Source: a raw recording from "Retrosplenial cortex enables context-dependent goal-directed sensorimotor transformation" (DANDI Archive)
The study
Thirsty head-fixed mice learn to lick for water within 1 s of a 3 ms single-whisker deflection, but only during one of two background noises, which alternate every 20 trials; licking after a 10 ms tone is always rewarded. The authors ask how context changes cortical activity from sensation to movement.

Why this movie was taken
It is one of many sessions, not chosen for its content. Awake mouse PB186 (female, C57BL/6), left dorsal cortex, widefield through the cleared skull; single cells are not resolved. jRGECO1a (line inferred): brighter means more population calcium, but blood volume also alters brightness. One dF/F panel, black -3.3%, white +6.0%, relative to each pixel's 25th percentile; no haemodynamic, motion or bleaching correction. Anterior right, lateral up, midline along the bottom; the top right corner is outside the brain and can flicker. Each frame averages 15 raw frames (0.15 s); 0 to 29.85 s. Pink noise: whisker not rewarded. Whisker deflections at 2.9 s (first lick ~3.3 s, no water), 13.1 s and 21.1 s (no lick response); no-stimulus trial at 29.7 s. Other movements are not listed. Approximate atlas positions (x, y %): whisker S1 (36,42), whisker S2 (34,26), tongue/jaw S1 (61,41), tongue/jaw M1 (74,52), anterolateral motor (80,66), whisker M1/M2 (70,81), retrosplenial (43,90).

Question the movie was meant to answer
Does cortical brightness change around whisker deflections, licking or at other times, and if so where and when?

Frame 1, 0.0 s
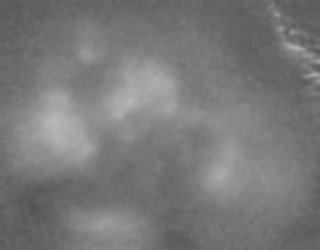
The system is the left dorsal cortex of an awake mouse, where sensory, motor and association areas exchange signals through the thalamus and long-range cortical axons. When a whisker is deflected, brainstem and thalamus normally relay the input to whisker S1 and S2 within tens of milliseconds. These project to whisker motor cortex, and in trained mice activity can reach the frontal and tongue/jaw areas that drive licking. Here pink noise marks the context in which a whisker touch earns no water, so the test is how far activity spreads, and whether it differs when the mouse licks anyway. jRGECO1a reports pooled calcium from many cell bodies and neuropil, and its decay blurs fast events; uncorrected blood volume adds slower changes.

Now, 2.9 s before the first deflection, the cortex is already active in a patchy way. Signal sits modestly above baseline across whisker S1 and the somatosensory cortex just anterior and lateral to it, in posterior cortex that is probably visual, near retrosplenial cortex, and in a frontal patch between tongue/jaw and whisker motor cortex. No listed stimulus explains this, so it is probably spontaneous activity, perhaps with whisking or other unlisted movement. A single frame cannot show whether it is rising or fading.

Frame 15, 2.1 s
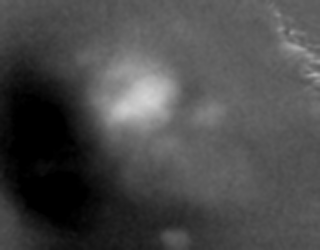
Before any whisker deflection, the cortex goes through its own sequence of activity. Population calcium first bursts in somatosensory cortex just anterior to whisker S1, probably part of the face map, reaching about +5% from 0.6 to 0.9 s. The orofacial somatosensory-motor strip follows, peaking near +6% at 1.1 s between tongue/jaw S1 and M1, while posterior, probably visual, cortex and a patch near retrosplenial cortex are also above baseline. The frontal signal fades by 2.1 s, leaving activity in whisker S1 and the face focus, which has returned to about +4%. Unlisted whisking or face movement could drive this through sensory feedback and motor copies, but spontaneous activity fits too.

Meanwhile posterior cortex falls from about +3% at 1.4 s to -1% at 1.7-1.8 s, rebounds to about +2.5% at 2.0 s, then plunges past the -3.3% floor at 2.1 s, with dimming reaching retrosplenial cortex. Calcium-insensitive recordings from this study show no drop this large in 0.15 s, so neurons there probably fell silent together through lost excitation or local inhibition, with blood volume a minor part. The first deflection will therefore reach a cortex already far from uniform.

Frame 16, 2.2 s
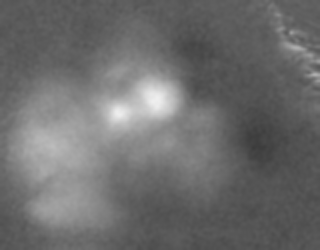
Posterior, probably visual, cortex switches from quiet to active within one 0.15 s step, its second rebound in 0.3 s and still about 0.7 s before the first deflection. Population calcium there jumps from below the -3.3% floor to roughly +2 to +3%, over much of the area that had dimmed. Blood volume cannot reverse this fast, so the dip was probably mostly neuronal. A uniform light change is unlikely, because frontal cortex near tongue/jaw M1 dims slightly meanwhile. Many posterior neurons probably fire together as inhibition or withdrawn excitation ends; in other awake mice, bouts of about 5 Hz occur spontaneously in visual cortex, where each cycle pairs depolarization with hyperpolarization (PMC12894671). Two reversals fit such a bout but do not yet establish a rhythm.

Somatosensory activity also strengthens and sharpens into two foci of about +5%, one in whisker S1 and one just anterior, probably in the face representation, while weaker signal extends toward tongue/jaw S1. Separate body maps may be driven by self-generated whisker or face movement, but no such movement is recorded here.

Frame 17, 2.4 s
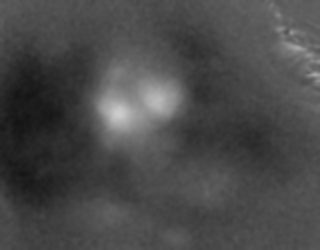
Posterior, probably visual, cortex drops back into quiet within one 0.15 s step, so the burst at 2.2 s was brief. Its population calcium falls from about +2 to +3% to roughly -2%, most deeply in its posterior and lateral part, while the medial part near retrosplenial cortex returns only to about baseline. High, low, high, low across four successive frames strengthens the idea of a 3-5 Hz swing, probably alternating synchronous firing and silence in thalamocortical circuits. Two cycles are still few, and 0.15 s averaging could disguise a faster rhythm. Blood volume is too slow to explain this.

Somatosensory cortex does not follow that silence: whisker S1 and the probable face focus both weaken but stay near +4% and +3%. The anterior focus loses more, leaving S1 slightly the stronger, and weak signal toward tongue/jaw S1 falls below baseline. Sustained sensory drive or slow indicator decay could hold these foci up, about 0.5 s before the first deflection.

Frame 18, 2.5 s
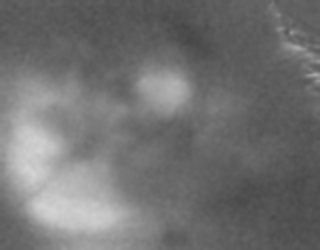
Posterior, probably visual, cortex fires together again, the fourth reversal in as many 0.15 s steps. Population calcium rises from about -2% to +4%, stronger than at 2.2 s, while the deflection is still about 0.4 s away. Five alternating states since 2.0 s strengthen the case for repeated synchronous swings, probably excitation and inhibition alternating in thalamocortical circuits. An interval of about 0.3 s suggests 3 Hz, but that is the limit 0.15 s averaging can resolve, so a faster rhythm remains possible. The activity peaks in a posterior-lateral zone and a medial band reaching toward retrosplenial cortex, with weaker signal anteriorly between them, so neighbouring visual areas probably take part unequally.

Whisker S1 meanwhile drops from about +4% to below +2%, while the probable face focus stays near +3%. The two somatosensory maps therefore have separable drives. S1's quick fall also weakens my suggestion that slow indicator decay held both foci up; the face focus probably still receives input.

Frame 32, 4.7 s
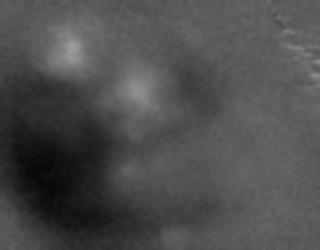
The first whisker deflection drives a compact response in whisker S1, and within another 0.15 s most of the dorsal cortex follows. At 2.9 s posterior-lateral cortex is active, while S1, the face focus and the area near retrosplenial cortex lie below baseline. At 3.0 s calcium in S1 jumps by about 4% to a small focus, with a weaker patch of about +2% near whisker S2, as thalamic input and S1-S2 connections would produce. By 3.2 s, just before the first recorded lick, calcium is raised across sensory and frontal areas, exceeding +6% medial and anterior to whisker S1, probably in limb or trunk sensorimotor cortex; a focus near tongue/jaw S1 joins and reaches +5% by 3.5 s. This spread is too broad for touch alone, so lick preparation, body movement and arousal probably contribute. Brain movement may add some signal, as the tissue edge also shifts.

The activation fades by 3.9 s. Somatosensory cortex in and around whisker S1 regains about +2 to +3% by 4.3 s, then narrows by 4.7 s to a focus between S1 and the face map, beside another in posterolateral, possibly auditory, cortex. Posterior cortex then falls to about -2 to -3%, probably renewed collective silence, perhaps deepened by delayed blood-volume changes.

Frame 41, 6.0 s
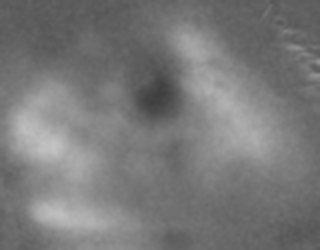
Posterior, probably visual, cortex swings between silence and firing in almost every 0.15 s step, then settles into activity. Its medial band reverses seven times in a row between 4.8 and 5.9 s, from about -3% to +1% and back, while the lateral core falls to the -3.3% floor at 5.4 s and again at 5.7 s; by 6.0 s both reach about +3%. Retrosplenial cortex joins the first swings. This second bout supports a repeating rhythm, probably alternating thalamocortical excitation and inhibition, though its true frequency remains unresolved, and it leaves blood volume a minor part of the earlier plunge. At 5.6 s the medial band is above baseline while a lateral patch stays low, so visual areas take part unequally.

Somatosensory activity shifts anteriorly to the probable face focus, which peaks near +3 to +4% at 5.6 s, collapses within 0.15 s and is below baseline at 6.0 s. Meanwhile an orofacial strip beside tongue/jaw S1 and reaching tongue/jaw M1 rises to about +2 to +3%. With no deflection near, unrecorded mouth or face movement could drive this switch, while local inhibition may quiet the face focus; spontaneous activity also fits.

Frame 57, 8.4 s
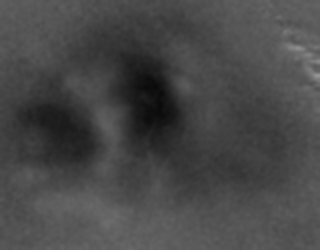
The cortex repeats the earlier sequence more strongly, handing activity from the probable face map to orofacial-motor areas, then falls into widespread quiet. Whisker S1 recovers by 6.2 s as the lateral orofacial strip dims. The face map reaches about +5% at 6.6 s, and by 6.8 s the burst exceeds +6% at its anterior border toward tongue/jaw S1, beside a smaller whisker S1 focus, as frontal cortex between tongue/jaw and whisker M1 joins. The face map then flickers, high at 7.2 and 7.5 s but near baseline at 7.4 and 7.7 s, while tongue/jaw S1 and M1 strengthen and stay near +3% until 8.3 s. No listed deflection or lick falls here, so unrecorded face or mouth movement, or an internally generated sequence, could drive it.

Posterior cortex stays active until 7.8 s, fades by 8.0 s, and at 8.4 s is near -2%, while the face map approaches the -3.3% floor. The orofacial strip drops from about +3% to below baseline in a single 0.15 s step at 8.4 s, which implies neuronal silencing. Delayed blood inflow could add a little to the more gradual face and posterior troughs.

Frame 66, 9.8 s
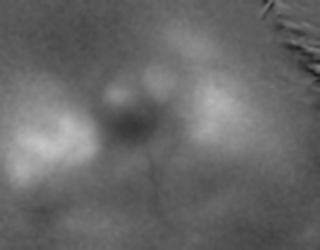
The cortex breaks its quiet in orofacial areas first, then in whisker S1. Tongue/jaw S1 jumps back to about +4% at 8.6 s and returns to baseline at 8.7 s, just as whisker S1 reaches about +6% with no listed deflection. S1 dips to about +2% at 8.9 s, then peaks again near +5% at 9.0 s as tongue/jaw and frontal motor cortex and an area near retrosplenial cortex rise to about +2 to +3%. Because orofacial cortex fires first, S1 does not simply start the sequence; self-generated mouth or whisker movement could drive both in turn, but a spontaneous event fits too.

Posterior, probably visual, cortex meanwhile falls below the -3.3% floor within 0.15 s at 8.9 s and is back near baseline by 9.3 s. That speed points to collective silence.

By 9.3 s only a medial focus, probably trunk, limb or parietal cortex, stands out. Posterior cortex then rebounds to about +4% and tongue/jaw cortex to +3% by 9.8 s. Whisker S1 splits: a small lateral focus stays active while its medial edge goes quiet, perhaps through local inhibition or delayed blood inflow.

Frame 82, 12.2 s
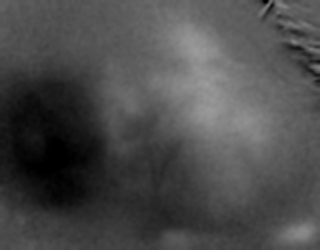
The cortex again shifts activity from posterior to orofacial-motor areas, now about 0.9 s before the second deflection. Posterior, probably visual, cortex is broadly active at 10.2 s, but its active subregions then change: an anterior crescent at 10.5 s, a medial band at 10.9 s, a lateral stripe at 11.7 s. This supports neighbouring visual areas being driven partly independently. By 12.2 s almost all of it is near or below the -3.3% floor, having stood near +1% one 0.15 s step earlier, so collective silence is far likelier than blood volume.

The probable face map flickers meanwhile, firing at 10.1 and 10.4 s (about +4%), falling to -2% at 10.8 s and bursting again near +5% at 11.6 s. A focus near the lateral edge of whisker S1 reaches about +4% at 10.9 s with no listed deflection. An orofacial-to-frontal strip has appeared by 11.4 s, before the last face burst, so the face-to-motor order is not fixed; by 11.7 s activity joins somatosensory cortex to tongue/jaw M1, reaching toward anterolateral motor cortex. It then weakens to about +2% near tongue/jaw S1. Unrecorded face movement or internal dynamics could drive this.

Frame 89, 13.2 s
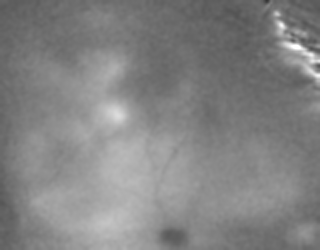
Whisker S1 again produces a compact response, now after the 13.1 s deflection. A small focus at its expected position appears within one 0.15 s step and reaches about +4 to +5%, with a weaker patch of about +3% near whisker S2. Thalamic input probably drives both, with S1-S2 connections contributing. Frontal signal rises modestly near whisker M1, but tongue/jaw M1 does not stand out, consistent with no lick. Brain movement shifts the tissue edge here, so the broad posterior-medial and frontal rise is less certain than the focus. The site, the S2 partner and the delay all match the response to the first deflection, which makes chance coincidence unlikely.

Beforehand, posterior cortex briefly fires in patches at 12.3 s, then plunges below the -3.3% floor by 12.6 s as the probable face map approaches or exceeds +6%. That focus fades by 13.1 s while posterior-medial cortex recovers to about +3%. Unrecorded face movement could drive it, and its place anterior to whisker S1 separates it from the evoked response.

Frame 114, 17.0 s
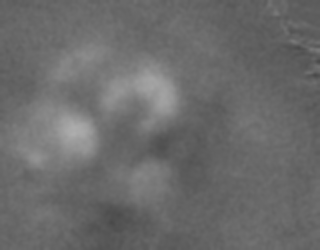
The cortex carries the whisker response into a brief wider activation, and later produces a near-global one without a listed stimulus. At 13.4 s, as S1 fades, medial limb or trunk cortex reaches about +4% and frontal cortex +2%, with the tissue edge still displaced; this resembles 3.2 s but is weaker, and no lick follows. By 13.8 s it has gone and cortex near whisker M1 is below baseline. Posterior, probably visual, cortex becomes strongly active, and by 15.0 s the probable face map and a lateral orofacial strip join it while medial sensorimotor cortex falls to about -2%.

By 15.8 s that medial cortex exceeds +5%, together with an arc from tongue/jaw M1 toward whisker M1. Body movement and arousal can probably recruit this pattern without touch; unlisted licking remains possible. Bright vessels and an edge shift show that brain movement or blood adds signal. Whisker S1 and the face map stay near baseline, the face map having sunk to -2% at 15.6 s, before the activation began; local inhibition or delayed blood inflow could hold them down.

It largely fades by 16.4 s, leaving a trunk, limb or parietal focus. By 17.0 s posterior cortex and an arc bordering the formerly quiet somatosensory patch reach about +3%.

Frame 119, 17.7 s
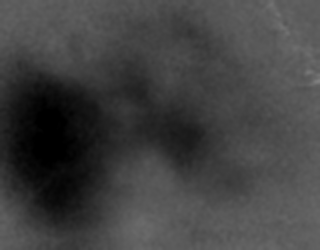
Posterior, probably visual, cortex moves from sustained local firing into fast synchronous swings and ends in widespread silence. Quiet begins at its posterior margin at 17.2 s, while a focus at its anterior edge stays near +3%. By 17.4 s quiet covers the posterior and medial parts, reaching about -3%, and the focus shrinks. The margin rebounds to about +1% at 17.6 s, then almost the whole region plunges, its core below the -3.3% floor, at 17.7 s. Low, high, low with little tissue-edge shift resembles 2.1-2.5 s and supports recurring swings, probably alternating thalamocortical excitation and inhibition, though 0.15 s sampling could disguise a faster rhythm. The earlier silence at one margin suggests visual areas are recruited unequally.

The arc bordering somatosensory cortex breaks up by 17.1 s. The probable face map flashes to about +1.5% at 17.6 s, as the posterior margin rebounds, and both collapse together, so shared input may briefly couple them. Cortex medial to tongue/jaw S1 is low in both final frames (about -2%), where delayed blood inflow may add to quieter firing. No deflection or lick is listed here.

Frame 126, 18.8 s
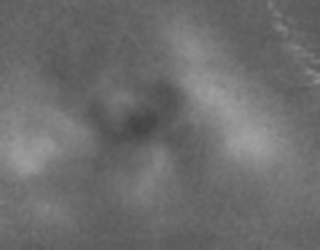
The cortex continues its fast swings in posterior, probably visual, cortex, passes through its widest silence so far, then lets activity move from the probable face map to orofacial-motor cortex. Posterior cortex rebounds to about +1 to +2% at 17.9 s, strongest medially, drops below the -3.3% floor at 18.0 s as frontal cortex dims to about -2%, recovers only partly at 18.2 s and is low again at 18.3 s. With the swings from 17.4 s, this gives a third bout of alternating states, probably thalamocortical, though its true frequency remains unresolved. The sparing of a narrow posteromedial stripe at 18.0 s shows that recruitment is unequal.

A focus between the face map and tongue/jaw S1 flashes with posterior cortex at 17.9 s, and whisker S1 jumps by about 4% at 18.2 s although no whisker is deflected. At 18.5 s the face map itself rises from about -2% to above +2% while lateral posterior cortex is still low, so any shared drive is intermittent. It falls quiet by 18.6 s; at 18.8 s a strip from lateral orofacial cortex to tongue/jaw M1 reaches about +2%. This order resembles 5.6-6.0 s. Unrecorded face movement or internal dynamics could drive it; no lick is listed here.

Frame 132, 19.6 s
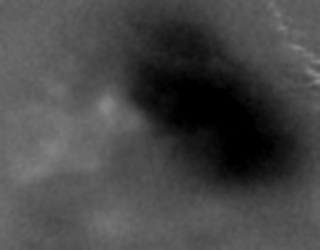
Orofacial-motor cortex moves from shared activity into its deepest silence so far, while posterior, probably visual, cortex does the opposite. The strip through tongue/jaw S1 to M1 peaks at about +3% at 18.9 s, with the probable face map joining. Between 19.1 and 19.2 s the strip falls to about -1 to -2%, as posterior cortex reaches about +3%. At 19.4 s a small lateral posterior focus and a band near retrosplenial cortex peak at about +4%, perhaps because these areas keep excitation that orofacial cortex has lost.

By 19.6 s orofacial cortex lies below the -3.3% floor and posterior activity has faded to about +1%. The abrupt steps suggest withdrawn excitation or inhibition; delayed blood inflow after the 18.9 s peak may add to the depth.

A faint focus between the face map and tongue/jaw S1 flashes to about +1% at 19.4 s inside this quiet zone, so the silence is not complete. A weak whisker S1 focus appears at 19.6 s. No listed deflection or lick explains this.

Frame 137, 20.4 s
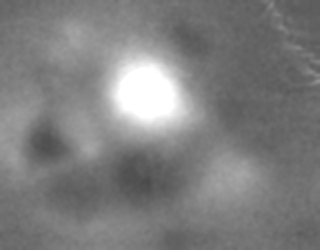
The cortex moves out of its deep orofacial silence by recruiting somatosensory maps stepwise, ending in an abrupt burst in the probable face map about 0.7 s before the next deflection. Activity spreads from the weak whisker S1 focus toward the face map by 20.0 s (about +2%), settles there at 20.1 s (about +3%) and weakens at 20.3 s. It then jumps beyond +6% within 0.15 s. Its place anterior to whisker S1 and its timing rule out the listed touch; unrecorded face movement could drive it, or rebound firing as inhibition lifts.

The orofacial strip stays near the -3.3% floor until 20.0 s and near -2% at 20.3 s, then rises slightly above baseline with the burst, while a frontal focus between tongue/jaw and whisker M1 reaches about +2%. Shared input or sensory-to-motor projections probably couple them. That final recovery is too fast for blood volume, so the trough was probably mostly neuronal.

Posterior, probably visual, cortex peaks near +2% at 20.0 s, then splits, its core falling quiet while surrounding patches stay active.

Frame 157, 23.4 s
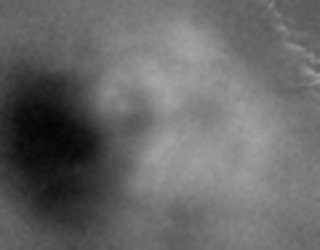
The face burst first passes to medial cortex, then the third deflection (21.1 s) evokes the weakest of the three whisker S1 responses. At 20.6 s cortex medial to tongue/jaw S1, probably forelimb sensorimotor, exceeds +6% as the face map drops to about +2%, and activity spreads medially before fading by 21.0 s. At 21.2 s the usual S1 site rises by about 2%, with a smaller step near S2; S1 peaks near +3% at 21.3 s and is fading at 21.5 s. One such step could be spontaneous, but site, S2 partner and delay match 3.0 and 13.2 s. No broad activation, tissue-edge shift or recorded lick accompanies it.

Tongue/jaw S1 then climbs gradually from 21.6 s to almost +6% at 22.1-22.2 s, with M1 near +3.5%, dips to about +2.5% at 22.7 s and returns to +4% at 23.0 s. This is too late for direct whisker relay and resembles earlier unprompted episodes, so unrecorded jaw movement is likelier.

Posterior, probably visual, cortex fires broadly from 22.1 to 22.4 s (about +4%), is below baseline by 22.7 s, and after brief recoveries nears the floor at 23.4 s, probably collective silence.

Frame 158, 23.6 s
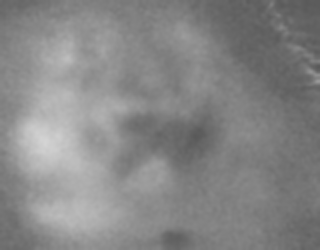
Posterior, probably visual, cortex rebounds from collective silence into synchronous activity within one 0.15 s step. Its population calcium climbs from near the -3.3% floor to about +4%, with little tissue-edge shift. Blood volume cannot reverse this fast, so the trough at 23.4 s was probably mostly neuronal. Rebound firing as inhibition lifts, or returning thalamocortical excitation, fits best; one reversal does not show that the fast swings have resumed. Activity is strongest in the posterior-lateral core that had been quietest, with a medial band toward retrosplenial cortex and a lateral, possibly auditory, patch near +3%, so neighbouring areas again take part unequally.

Sensorimotor cortex loses activity meanwhile: the zone medial to tongue/jaw S1 drops from about +2% to near baseline and frontal cortex weakens to about +1%, while a small limb or trunk focus persists. These opposing changes argue against a uniform light change. No listed deflection or lick explains them.

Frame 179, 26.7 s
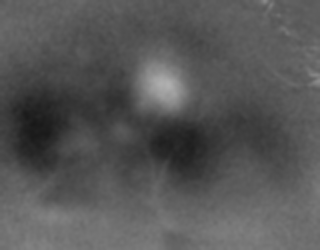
The cortex goes from a broad orofacial-frontal silence to another widespread activation with no listed stimulus, then quiets around one active face map. By 24.0 s, tongue/jaw and frontal motor cortex fall to about -2%, while posterior, probably visual, cortex stays active, reaching about +5% at 24.2 s. At 24.6 s a whisker S1 focus (about +3%) and a more medial, probably limb, focus flash inside the silence's border.

Within 0.15 s at 24.9 s, medial limb or trunk cortex rises to about +4% and an arc toward whisker M1 to +3%, with retrosplenial and posterior cortex also high; the probable face map is still below baseline. The tissue edge shifts in the same step. A focus beside tongue/jaw S1 follows, about +4.5% at 25.2 s, and limb or trunk cortex peaks again above +5% at 25.5 s. This repeats 3.2 and 15.8 s, supporting body movement and arousal as the drive, though movement or blood adds signal.

Visual areas then disagree: at 26.1 s a central patch reaches +3% between quiet neighbours. By 26.7 s posterior cortex and cortex medial to tongue/jaw S1 drop to about -2 to -3%, while the face map rises to about +3%.

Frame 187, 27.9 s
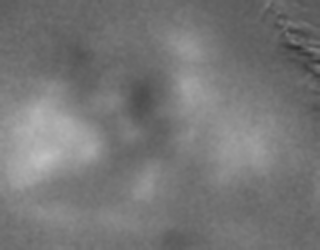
The probable face map fires in two separate bursts, after which orofacial-motor cortex becomes active, with no listed deflection or lick. Face calcium peaks near +5% at 26.9 s, falls below baseline by 27.2 s, then jumps from about -1% to above +4% between 27.3 and 27.4 s. Foci beside tongue/jaw S1 and between tongue/jaw and whisker M1 appear within the same 0.15 s, so shared input or fast sensory-to-motor projections probably link these areas. By 27.6 s the face map is quiet again, and at 27.9 s a strip from lateral orofacial cortex to tongue/jaw M1 reaches about +2%. Repeated face movement or local excitation followed by inhibition could drive the bursts.

Posterior, probably visual, cortex eases at 26.9 s, dips again at 27.2-27.3 s beside an active, possibly auditory, patch, rebounds with the second face burst and stays active, reaching about +3%. The trough medial to tongue/jaw S1 at 26.7 s half lifts within 0.15 s, so it was probably mostly neuronal.

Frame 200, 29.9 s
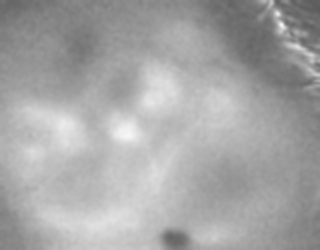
Orofacial cortex now launches another near-global activation, about 1 s before the no-stimulus trial at 29.7 s. Activity dwindles at 28.2 s to small foci, one ringed by quieter face cortex. At 28.4 s whisker S1 lights up first (about +3 to +4%), and cortex between tongue/jaw S1 and M1 rises from 28.5 s. At 28.8 s S1 is weaker while this orofacial zone reaches +6%, matching the strongest seen there. Unlisted licking or jaw movement probably drives it, with arousal then recruiting more areas.

By 29.3 s the face map, posterior, probably visual, cortex and medial cortex have joined; the orofacial peak eases at 29.1 s but returns to about +5 to +6% at 29.4 s. At 29.9 s compact foci remain in the face map and at the medial edge of whisker S1 (about +5%), although no whisker was deflected. Tissue-edge shift and vessel-like streaks mean movement or blood adds to the broad rise, less so to these foci.

S1 therefore makes foci unprompted, so no single response proves a touch effect. What is harder to explain by chance is that all three deflections are followed, at the same site and delay, by paired S1 and S2 steps.

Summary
The dorsal cortex behaved as a set of sensory and motor maps that were rarely quiet, exchanging activity through thalamic and cortical connections. Posterior, probably visual, cortex alternated between shared firing and silence in successive 0.15 s steps in three bouts (1.8-2.5, 4.8-5.8 and 17.2-18.2 s), too fast for blood volume. The probable face map, anterior to whisker S1, burst repeatedly (0.6-0.9, 2.2, 6.6, 11.6, 12.6, 20.4, 26.9 and 27.4 s), and activity often then moved into orofacial or limb areas. Widespread activations came just before the first recorded lick (3.2 s), more weakly after the second deflection (13.4 s), and without a listed stimulus (15.8, 24.9-25.5, 28.8-29.9 s), probably reflecting body movement and arousal, with some brain-movement or blood signal. Against this background, each deflection was followed by a small whisker S1 response. Orofacial cortex was most silent at 19.6-20.0 s and recovered by 20.4 s. Spontaneous or self-generated activity was as large as anything linked to a whisker.

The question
Yes, though most changes fall outside the listed events. After all three deflections, whisker S1 rises at the same site in the next frame, with a weaker rise near S2: to about +4% (3.0 s), +4 to +5% (13.2 s) and +1%, peaking near +3% (21.2-21.3 s). The first spreads across cortex within 0.15 s, just before the lick; the second spreads more weakly, without a lick; the third does not. Touch, licking and movement cannot be separated in that spread. Tongue/jaw activity at 21.9-22.5 s is too late for direct relay and has no recorded lick. S1 also lights up unprompted (8.7, 18.2, 28.4 s). Three deflections in one noise cannot show a context effect.

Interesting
1. Posterior cortex flips repeatedly between activity and silence, with neighbouring areas joining unequally. This could be the roughly 5 Hz rhythm reported in mouse visual and retrosplenial cortex (PMC12894671). I am confident the flips are neuronal, since calcium-insensitive controls lack them, but unsure of the frequency. Full-rate frames and visual cortex or thalamic recordings would test it.

2. The probable face map bursts before orofacial-motor cortex in several episodes, but the strip appears before the 11.6 s burst. Face movement feedback or local excitation followed by inhibition could explain this. I am confident of the bursts, less so of the map's identity or any causal order. Face video, tactile mapping and brief silencing of the face map would help.

3. At 15.8 and 24.9 s, medial limb cortex and a frontal arc activate widely while whisker S1 and the face map stay near or below baseline. Arousal or movement may recruit cortex while local inhibition holds these maps down, though delayed blood inflow could mimic it. My confidence is low. Pupil and body tracking, with calcium-independent reflectance, would separate these.

